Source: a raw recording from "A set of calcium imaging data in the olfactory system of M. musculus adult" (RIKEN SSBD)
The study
In vivo two-photon imaging of GCaMP signals at several stages of the adult mouse olfactory system, comparing activity during nasal airflow (natural breathing, artificial sniffing or continuous flow) and during odors at several dilutions.

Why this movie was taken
It is one trial of a concentration series that also includes a blank and amyl acetate at 1:100, 1:300 and 1:8100. Here the odor is amyl acetate 1:900 (read from the file label). The mouse is tracheotomized, with artificial sniffing at one cycle per 0.6 s (inferred). Mitral/tufted cells, probably their dendrites in glomeruli (inferred), express GCaMP3, brighter when calcium rises. Both panels show the same 473 x 24 µm strip, 0.66 µm per pixel, enlarged 3x. Top: fluorescence in gray, lightly smoothed. Bottom: dF/F against the mean of 48-53 s, blurred by 4 µm: black no change, red +30%, yellow +80%, white +150% or more, blue -25%, cyan -50%. There are 202 frames, 0.109 s apart, each the mean of 3 scans, from 48.0 to 69.8 s of a 73 s recording. Stimulus times were not recorded; odor onset near 55 s is inferred, and offset is unknown. Motion and bleaching are uncorrected, so tissue shifts can produce false dF/F changes; detector offset is not subtracted.

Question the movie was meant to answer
Does fluorescence in the strip change around the inferred odor time, and if so where, when, in which direction, and with any relation to the sniff cycle?

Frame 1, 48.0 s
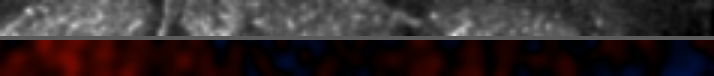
The strip probably crosses several glomeruli of the olfactory bulb, where mitral and tufted cells spread their apical dendritic tufts. GCaMP3 fills fine, speckled neuropil, and two narrow dark gaps, probably vessels or unlabelled tissue, divide it into stretches of about 100-150 µm. Mouse glomeruli have a median effective diameter near 78 µm (PMC12686850), so one stretch may hold more than one. One end of the strip is dim and holds little labelled dendrite.

In the normal bulb, each glomerulus collects axons from sensory neurons sharing one odorant receptor. Their glutamate depolarizes the tufts and lets calcium in, while periglomerular and granule cells inhibit the same cells. Airflow alone can drive this input, at least partly because sensory neurons are mechanosensitive (PMC7378796). Here the tracheotomy separates nasal airflow from breathing, so artificial sniffs set the rhythm. Amyl acetate at 1:900 will test which tufts gain or lose calcium beyond that airflow-driven activity.

For now the system is in its pre-odor state, inside the baseline window. Calcium is slightly above its mean, by about 8% on average and at most 15%, in the tufts at the end opposite the dim one, while the rest sits within a few percent of baseline. This may be one glomerular territory caught at an active sniff phase, but a single frame cannot separate that from spontaneous firing or slight tissue movement. The small decrease at the dim end is probably noise on a weak signal.

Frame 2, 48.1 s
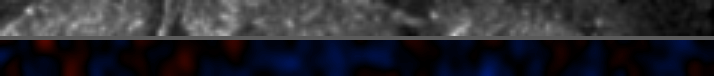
The tufts lose their mild elevation within one 0.11 s step: the end that stood about 8% above its mean is back at the mean, the middle sits about 4% below it, and only a few small patches stay raised. GCaMP3 can probably follow a fall this small and fast. Indicators of its class decay at about 1-5 per second, and GCaMP3 transients in beating heart cells decay in about 0.2 s (PMC4630588). The mean is also not a calcium-free floor, so the signal can fall through it while calcium is still clearing.

The idea of one glomerulus caught at an active sniff phase therefore stays open. The dip also touches other probable glomeruli, as shared airflow could produce, but a slight axial shift of the bulb or scan noise could do the same. The speckled dendrites and the dark gaps keep their places, so little sideways movement occurred. A sniff-linked rhythm would have to recur about every five to six frames, which these two cannot show.

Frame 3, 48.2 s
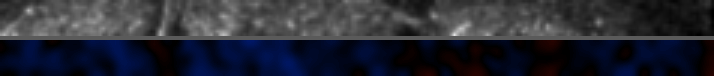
The tufts show no odor-like response over this step, only a further slide of a few percent. Those in the half of the strip opposite the dim end now average about 4-5% below their mean, while the other half stays near baseline with a few faint raised patches. The dendritic speckle and dark gaps hold their positions.

A value below baseline here need not mean inhibition. The reference averages about eight artificial sniffs, so any tuft whose calcium follows airflow must fall below that mean between sniffs. The end that began about 8% high has now drifted down over two steps, the pace expected of calcium and GCaMP3 decaying after a sniff, although noise and slight axial movement remain possible. If sniffing drives it, the same tufts should rise again within the next three or four frames.

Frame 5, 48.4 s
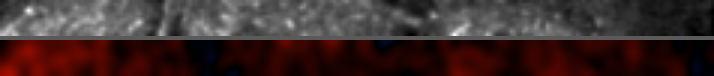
The tufts at the end opposite the dim one regain calcium signal, climbing over two steps from about 4% below their mean to about 10% above it, with patches near 20%. This is the return that sniff-driven input should produce. The rise spans about 0.2 s, which GCaMP3 can follow, and it comes about 0.4 s after the first high frame. That fits a 0.6 s cycle only if the next peak is still to come or the first was already fading.

The middle and the stretch toward the dim end rise too, by about 5-10% from their low to reach some 5-6% above the mean. The stretch toward the dim end lifts first, while tufts just beyond the first dark gap are still about 7% low one step earlier and only reach baseline now. Airflow could depolarize several glomeruli together through mechanosensitive sensory neurons, unlike a selective odor. But ventilation- or pulse-linked axial movement would also brighten many tufts together, and the unchanged speckle positions exclude only sideways shifts. Further cycles are needed; one return is not a rhythm.

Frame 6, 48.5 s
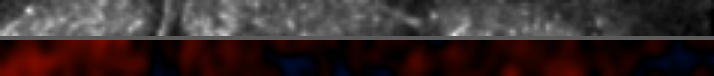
The tufts at the end opposite the dim one hold their mild elevation, about 9% above the mean and up to 16% in patches, and it now reaches the first dark gap. Staying high over two frames fits GCaMP3, which outlasts the calcium entry it reports, better than single-frame noise does. It comes 0.5 s after the first high frame, so it still allows a 0.6 s sniff cycle without establishing one.

Just beyond that gap, the lagging tufts climb from baseline to about 6% above it, while the middle of the strip slips from about 5% back to near baseline. Separate glomeruli with different receptor input and local inhibition could peak at different phases of a sniff this way, and a uniform brightness change could not. However, these changes are only a few percent, and uneven axial movement could also produce them. The sustained rise of the end territory should fall over the next few frames if sniffing drives it.

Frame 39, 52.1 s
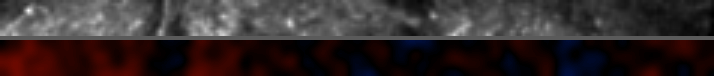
The end-territory tufts, opposite the dim end, keep an airflow-like rhythm before odor. About six expected sniffs later they are again about 7% above their mean, up to 14% in patches, with no lasting gain or loss. Over the latest cycles they fall from this level to about 4% below baseline in 0.2 s, then recover within 0.2-0.3 s, and their peaks recur every 0.6 s.

The order also repeats. The stretch beyond the second gap and the middle lift first and fade early, the end territory follows about 0.06 s later, and the tufts just beyond the first dark gap rise last, about 0.1 s after the middle. Such lags would be expected if glomeruli receive airflow-driven input with different delays, shaped by local inhibition, and GCaMP3 smooths the result. The ordered recurrence favors sniff-locked calcium, and the dendrites show no sideways movement with the cycle. Rhythmic axial movement, which could tilt the bulb through focus unevenly, remains possible because neither breathing nor sniff times were recorded. An odor effect must exceed this cycle or change its timing.

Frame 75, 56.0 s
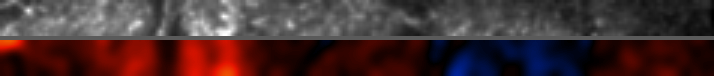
The tufts now seem to be responding to amyl acetate, and two territories join in sequence. Those just past the first dark gap first dip, to about 8% below baseline from 53.6 to 55.0 s, then rise abruptly near 55.1 s to 34% by 55.7 s and 25% now. During most of the dip the end territory and the middle keep pulsing, so airflow had not stopped; slow spontaneous activity or inhibition is likelier. Near 55.0 s one cycle is missing in the middle and weak in the end territory, perhaps from odor switching.

The end territory follows about one sniff later, climbing from baseline to 28% between 55.5 and 55.7 s and falling to 11% now, so odor-bearing sniffs probably deepen its rhythm. The middle gains too, up to 10%. In this first shared cycle the three crest together, and past-gap tufts no longer lag.

Beyond the second dark gap, calcium averages only a few percent below baseline, reaching 9% below at 55.4 s and nearly recovering at the next peak; one bright streak loses more. Suppressed tufts usually show reduced glutamate input (PMC8059884), so weaker drive is as plausible as local inhibition. Unequal changes between neighbors and stable speckle argue against uniform brightening or sideways movement, but a local focus shift could mimic the loss, and the timing fits only an inferred onset.

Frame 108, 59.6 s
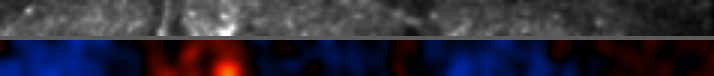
The odor response has narrowed to one glomerular territory: the tufts just past the first dark gap peaked near 40% above baseline at 56.3 and again at 57.5 s, then weakened to about 27% at the last cycle peak and 14% now, at the cycle's low point. GCaMP3 would largely fade within about a second without fresh calcium entry, so receptor input probably continues with each sniff. Calcium stays highest, near 40-50%, in one patch at this territory's far edge, perhaps because some dendrites are driven harder.

The end territory has lost its gain. Its peaks of 34%, 26% and 12% on successive sniffs shrank to about 5% by 58 s, and it now swings between about 5% above and 9% below baseline, close to its pre-odor rhythm. The middle's smaller gain ended even sooner, near 57 s. Glutamate input to mitral and tufted cells often adapts over successive odor inhalations (PMC8059884), which could explain this; inhibition recruited by the active glomerulus is an alternative.

Beyond the second gap, the loss averages only about 3-4% and largely lifts at each cycle peak, except in small patches 10-15% down, so sniff-driven input probably still reaches these tufts. Past-gap tufts again peak after the middle from about 56.9 s, so their lag was lost only briefly.

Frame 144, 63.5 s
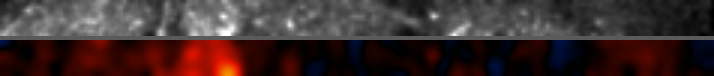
The tufts just past the first dark gap regain part of their odor response before fading again. Their calcium, which averaged about 16% above baseline near 60-60.5 s, climbs from 61.0 s to a peak near 34% at 61.8 s, then declines to a range of about 12-25% now. Near 61.0 s the end territory, the middle and the dim end also lift together for one or two sniffs, to about 10%, 7% and 7%. A shared step like this suggests a change in the air stream, perhaps odor being switched off, rather than recovery inside one glomerulus.

Elsewhere the system has largely returned to its pre-odor state. The end territory swings from about 6% below its mean to 9% above it, and beyond the second gap calcium now crosses baseline each cycle, its streak having recovered from about 9% below. Recovery rules out bleaching as the main cause of that loss; returning input or fading inhibition fits, though focus drift could also reverse.

The far-edge patch ranges from about 30% to 47% and pulses with the sniffs, so it probably still reports calcium, although it touches the strip's border, where slight movement could add a gain. Eight seconds after inferred onset this needs continuing input, such as lingering odor. The middle and end territory peak first and past-gap tufts last, so sniff-linked timing persists on top of the raised calcium.

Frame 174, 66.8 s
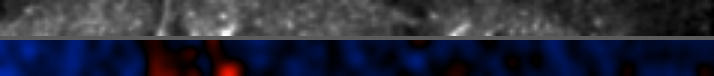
The odor response in the tufts just past the first dark gap has largely ended. Territory-wide calcium fell from 25% at 63.5 s to below 10% after about 64.3 s and now cycles between baseline and about 8% above. Receptor input has probably fallen because odor cleared or sensory neurons adapted; the unknown offset leaves both possible.

Two spots stay raised throughout the cycle. The far-edge patch, at about 15-25%, still pulses by nearly as much as before odor, so some of its signal is probably calcium left from the response or renewed by each sniff. A band along the first gap, near 6-8%, barely pulses; it could be out-of-focus glow, a vessel change or a small focus shift. Sideways drift of the tissue is only about 0.1 µm, too little to be the main cause of either, but axial drift cannot be excluded.

Sniff-linked calcium continues, the stretch beyond the second gap rising first, then the middle, and the end territory about 0.1 s later. The end territory still reached 9% at 65.3 s but in the latest cycle swings only between baseline and about 9% below. Slightly weaker airflow-driven input, inhibition, bleaching or focus drift could explain this small sag.

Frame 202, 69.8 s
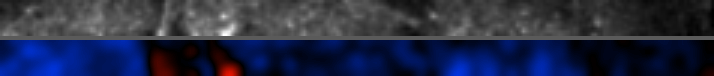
The tufts are back to mainly sniff-linked activity, with little left that can be assigned to amyl acetate. Over the final cycle, calcium beyond the second dark gap crests first, the middle follows, and the end territory peaks last, then all fall together within about 0.3 s. Tufts just past the first gap reach about 12-14% and return near baseline; such a small swell resembles their slow pre-odor fluctuations more than a renewed response. Their far-edge patch stays near 15-30% and still pulses, so it may hold a little lingering calcium, though a focus shift could add to it.

The end territory, which reached about 6% at 68.8 s, now peaks about 4% below baseline and falls to 14% below it. Tufts beyond the second gap fall about 10%, and a bright streak there dims too. One weak airflow cycle could do this, but so could inhibition, focus drift or axial movement. A blank trial of the same strip shows a similar late sag of about 5% in the end territory, so the slower part of this decline does not need odor; bleaching may contribute.

Overall, the best odor evidence is the pair of mid-trial gains, sustained past the first gap and brief in the end territory, at an inferred onset. The losses elsewhere are less secure.

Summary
In the olfactory bulb, sensory axons excite mitral and tufted cells in glomeruli, local interneurons restrain them, and GCaMP3 reports the resulting calcium. Before odor (48-53.5 s), the presumed tufts pulsed every 0.60 s, the end territory (opposite the dim end) by about 7% either side of its mean, consistent with airflow-driven input. Just past the first dark gap, calcium dipped about 8% from 53.6 to 55.0 s, rose abruptly near 55.1 s and peaked near 40% at 56.3 and 57.5 s. It weakened near 60 s, partly regained strength at 61-62.5 s (34% at 61.8 s) and fell below 10% after about 64.3 s. The end territory joined about one sniff later, near 55.6 s, with peaks of 28-34% that were gone by about 58 s; the middle gained about 10% even more briefly. Tufts beyond the second gap averaged only 3-4% low, more in a few patches, and later recovered. By 69.8 s most territories sat below baseline at their cycle trough; weaker airflow drive, bleaching or focus drift could contribute.

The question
Yes, with limits. Fluorescence rises at the inferred odor time, past the first gap near 55.1 s and in the end territory near 55.6 s, and sniff-period pulses ride on both gains. The blank trial of the same strip helps to judge them. There the end territory stays within about 5% of baseline on cycle average, while it gains in all four odor trials, so its brief response is the more specific. The past-gap tufts also swell in the blank, to about 20% on cycle average near 57-58 s, but not for long: at 61-62.5 s they average 5%, against 20-27% in the four odor trials. The middle's gain grows with concentration, from none at 1:8100 to about 44% at 1:100. The decrease beyond the second gap is hardly larger than in the blank and remains unproven. The far-edge patch rises in every odor trial and pulses, so it is probably mostly calcium; sideways drift is only about 0.1 µm. The 0.6 s rhythm is present before odor and in the blank, without sideways movement, but sniff times were not recorded, each condition here is one trial, and axial movement was not measured, so odor causation and sniff locking are supported rather than proven.

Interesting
1. Calcium past the first gap falls for about 1.4 s before the rise. Neighboring territories keep pulsing through most of it, so a sniff pause is unlikely. The 1:300 trial has a smaller dip, the 1:100 trial none, and the 1:8100 and blank trials rise instead, which points to slow spontaneous fluctuation in this territory. Separately, one cycle near 55.0 s is missing in the middle and weak in the end territory; the other odor trials show weak or disturbed cycles near onset, and the blank shows no clear loss there. Switching of the air stream could do this. Recording nasal flow and repeating with clean air would test both.

2. The past-gap response weakens near 60 s, then partly returns at 61-62.5 s, just after several territories lift together near 61 s. In the 1:100 trial the middle's long gain ends at about the same time, so odor may have been switched off near 61 s, about 6 s after onset. The past-gap gain is also larger at 1:900 and 1:8100 than at 1:300 or 1:100. Nearly half of mitral/tufted glomeruli in other work rise and then fall with concentration, attributed to growing inhibition (PMC11908152), so partial release from inhibition as odor clears could produce the rebound. I am sure of the two phases, not their cause. Odor-concentration recording, repeated trials and imaging of sensory axon terminals would help.

3. Tufts past the first gap peak about 0.1 s after the middle before odor. The lag nearly vanishes in the first shared odor cycle, at 55.7 s, and is back by 56.9 s, when calcium there is still high, so calcium carry-over does not explain it well. Odor may advance their first strong input, but one cycle sampled every 0.11 s is weak evidence. Faster imaging aligned to sniffs, with a calcium-insensitive reference, would test this.

